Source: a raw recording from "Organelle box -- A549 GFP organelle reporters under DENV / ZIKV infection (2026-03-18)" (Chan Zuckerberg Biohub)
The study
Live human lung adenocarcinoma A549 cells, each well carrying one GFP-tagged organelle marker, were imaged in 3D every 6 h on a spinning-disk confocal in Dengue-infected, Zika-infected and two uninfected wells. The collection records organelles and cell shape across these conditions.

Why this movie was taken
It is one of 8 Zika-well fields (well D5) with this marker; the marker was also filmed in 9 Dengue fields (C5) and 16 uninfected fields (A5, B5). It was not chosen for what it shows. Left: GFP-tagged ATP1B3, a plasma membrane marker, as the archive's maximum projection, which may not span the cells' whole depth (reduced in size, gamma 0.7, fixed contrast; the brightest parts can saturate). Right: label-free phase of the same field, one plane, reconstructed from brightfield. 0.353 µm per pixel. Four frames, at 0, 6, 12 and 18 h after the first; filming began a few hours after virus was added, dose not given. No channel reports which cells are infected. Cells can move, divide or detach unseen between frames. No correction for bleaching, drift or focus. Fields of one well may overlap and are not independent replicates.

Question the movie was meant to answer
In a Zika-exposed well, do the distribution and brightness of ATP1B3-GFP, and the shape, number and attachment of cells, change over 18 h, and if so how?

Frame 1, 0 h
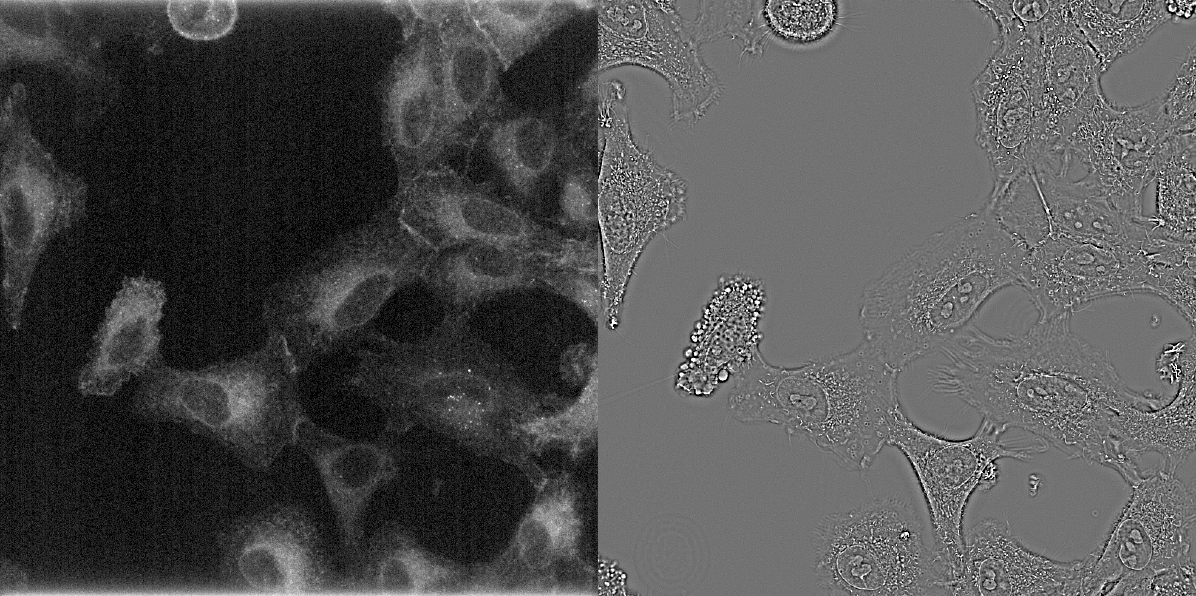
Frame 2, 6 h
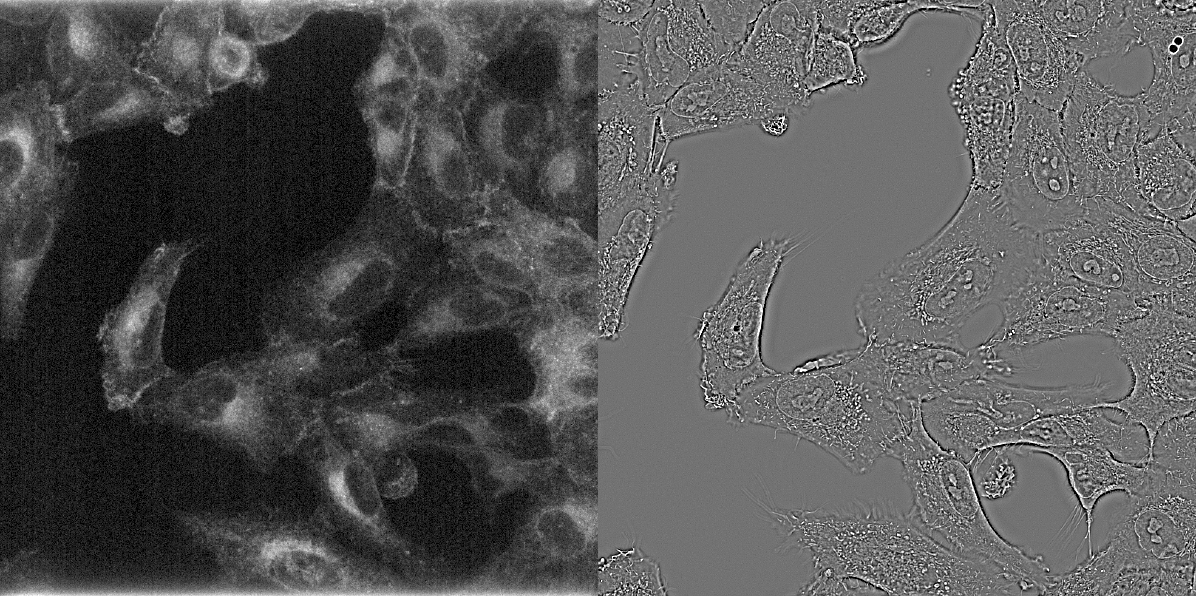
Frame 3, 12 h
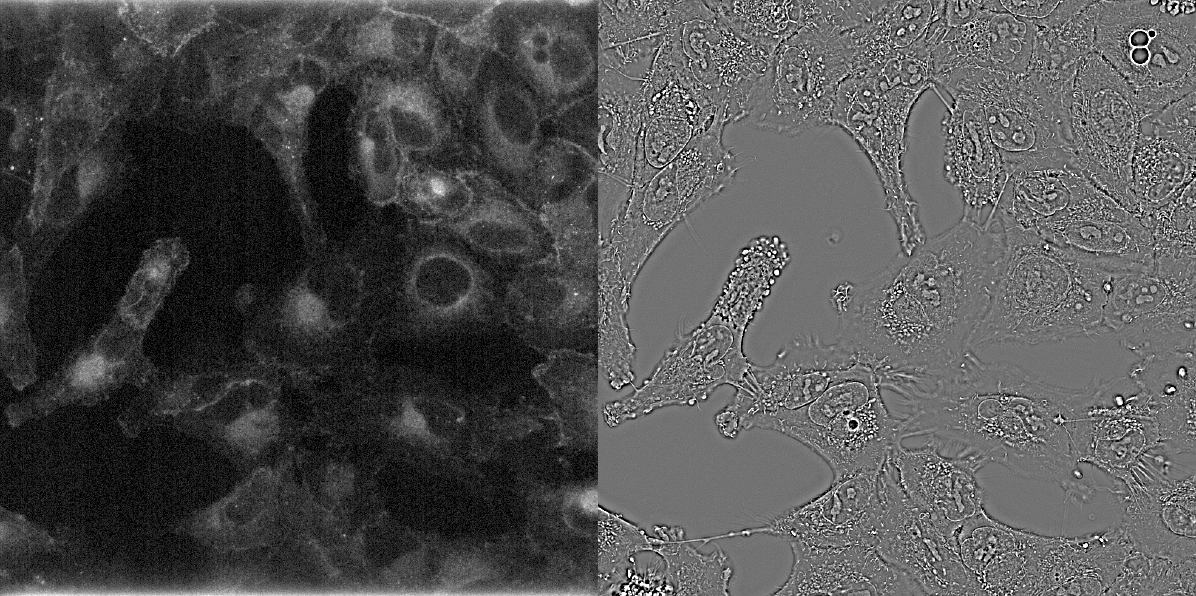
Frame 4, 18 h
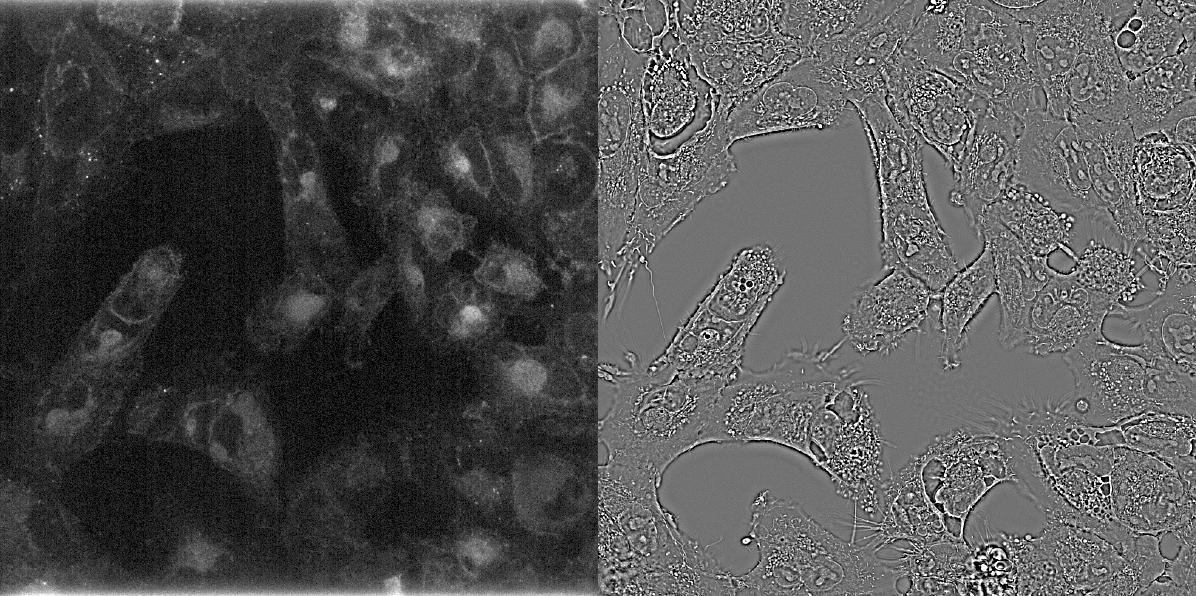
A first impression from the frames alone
ATP1B3 gathers into compact juxtanuclear bodies that press into the nucleus. Seen: the loose perinuclear haze of 0 h becomes crescents and a few masses at 6 h, and compact rounded masses at 12 and 18 h. Several fill smooth zones in phase, rimmed by granules, against a bent or dented nucleus. From earlier notes: the automatic spot count rose 2, 10, 10, 15, also rose in a second Zika field, and did not rise in three uninfected fields. Inference: a plasma-membrane pump subunit may be held in ER gathered by Zika on one side of the nucleus. A compacted Golgi, an aggresome-like body or gathered recycling endosomes would look alike at this resolution.

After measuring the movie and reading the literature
Sodium-pump marker condenses beside nucleus in virus wells
In the Zika- and dengue-exposed fields examined, a tagged sodium-pump subunit that starts as a loose haze beside the nucleus shrank to a smaller patch within 6–12 hours, which it did not do in two uninfected fields; one possible but untested reason is that it is held in the membrane factory these viruses are known to build there.

What could not be tested comes first: no channel shows virus, ER, Golgi or aggresomes, and each virus has one well. Cause and mechanism are therefore inference. Masked scoring, once recognised crops were removed, did not separate Zika masses from uninfected ones (compact 1/7 against 2/15).

A sodium-pump subunit should mostly sit at the cell surface, yet in these A549 cells much ATP1B3-GFP lies around the nucleus even without virus, as a one-sided haze plus a nuclear rim. I infer a biosynthetic pool in ER and perhaps Golgi.

The described narrowing is seen. Measured independently of surrounding brightness, median patch area falls within 6-12 h in 4 of 4 virus fields, which are three independent areas (Zika_8 195 to 93, Zika_4 158 to 91, Dengue_8 174 to 94 µm²), and in 0 of 2 uninfected fields by 12 h. It partly reverses at 18 h in Zika_4 and Dengue_8, and one uninfected field narrows then. One cell followed throughout halves, 183 to 92 µm², without brightening; a second narrowed and widened again. So the pump condenses rather than accumulates, and the rest of the cell dims.

Single masses are not diagnostic: uninfected cells have patches and dented nuclei too. In phase, after 0 h, 27 of 182 virus-well masses have a core less granular than the ring, against 0 of 73 uninfected; but 155 do not, and 2 of 27 uninfected masses at 0 h do.

A maximum projection could turn cell rounding into a bright patch, and may miss part of the cell. This is unlikely for the central cell, still flat at 12 h, and wells were filmed alike; but three-dimensional shape is untested.

The favoured explanation, about even odds, is ER-resident ATP1B3 gathered with ER into the replication compartment. Nearest known is PMC10754076, where ER clusters merge beside the nucleus in Zika and dengue infection; in A549, one-sided clusters occur in about 80% of Zika-infected cells by 24 h. Factories can be ringed by mitochondria, and unassembled pump subunits stay in the ER. A compact Golgi or recycling endosomes are the main rival, helped by the early timing and by the majority of masses lacking a smooth zone.

The record has no paper, and searches found no ATP1B3 in such a body. What remains new is only the pump marker's narrowing. Decisive tests: dsRNA with ER and GM130 stains, Endo H, surface labelling, and truly blind scoring of all fields.

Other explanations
(1) Compacted or repositioned Golgi or recycling endosomes holding ATP1B3 (about 25%). For: uninfected cells normally have a one-sided juxtanuclear patch; 85% of virus-well masses sit in ordinary granular cytoplasm; early timing. Against: Golgi is reported dispersed or lost in Zika infection; some masses fill a granule-poor zone. Not testable without GM130 or RAB11 in the same cells.

(2) Aggresome-like body of misfolded ATP1B3-GFP (10%, overlaps the favoured reading). For: ZIKV makes vimentin-caged aggresome-like clusters in A549. Against: peak intensity does not rise. No vimentin or ubiquitin stain.

(3) Stress, rounding, crowding or a well difference unrelated to virus (12%). For: condensed cells are frequent at 18 h; only one well per virus; the dense uninfected1 field also narrows (143 µm²) and gains masses at 18 h. Against: the central cell is still flat at 12 h; two virus wells change and two uninfected wells do not by 12 h.

(4) Projection, focus or display artefact (3%). A maximum projection stacks signal at the thickest part of the cell, so rounding alone could make a patch, and a range that misses part of the cell could dim the rest. It cannot easily explain shrinkage in a cell that stays flat, nor a difference between wells filmed in the same way. Dimming inflates the surround ratio but not the 60%-of-peak area. Saturation is at most 0.15%. Three-dimensional shape is untested, and GFP and single-plane phase may not share a plane.

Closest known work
Nearest: PMC10754076 (opened passages): live imaging of ER clusters merging into perinuclear main replication compartments in ZIKV-infected HeLa cells, DENV also. Same geometry; uses an ER marker, no ATP1B3 in the passages read. Left as new here: only that a plasma-membrane pump subunit's perinuclear pool narrows in virus-exposed fields.

PMC13288479 (opened passages): A549; ZIKV and WNV replication vesicles cluster on one side of the nucleus with GRP78, modified ER and a vimentin cage. Same cell line, fixed stains. It reports mitochondria colocalising with WNV clusters, which differs from granule-poor cores.

PMC8435300 (opened passages): EM of ZIKV factories ringed by mitochondria in one line but close to altered ER in another, Golgi missing; no pump protein in the passages read.

PMC8192048 (opened passages): review of ER retention of Na,K-ATPase subunits, mislocalisation in influenza; no flavivirus in the passages read.

PMC7363852 (opened with find terms): Na,K-ATPase inhibitors block ZIKV; no ATP1B3 location in the passages returned.

PMC7073107 (abstract only): hypercapnia retains the beta subunit in ER. PMC13517270 (abstract only): ZIKV NS3 drives a replication-compartment-like structure.

No paper placing ATP1B3 in a ZIKV or DENV juxtanuclear body turned up in checks.

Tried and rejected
Area fraction above a local ratio of 1.6 or 1.8 did not separate conditions. Edge width did not differ consistently, so 'sharper edge' is not supported. First masked scoring, 60 random crops: of 5 clear bodies 3 were Zika 18 h and 2 uninfected. Second masked scoring, 32 masses: 8/16 virus against 3/16 uninfected compact, but six crops were recognised; without them 3/11 against 2/15, which is no firm difference. One crop scored smooth by eye (dengue, number 16) had a granularity ratio of 1.18, so eye and measure disagree there. Following a second cell failed at 18 h. 'Presses into the nucleus' is not specific.

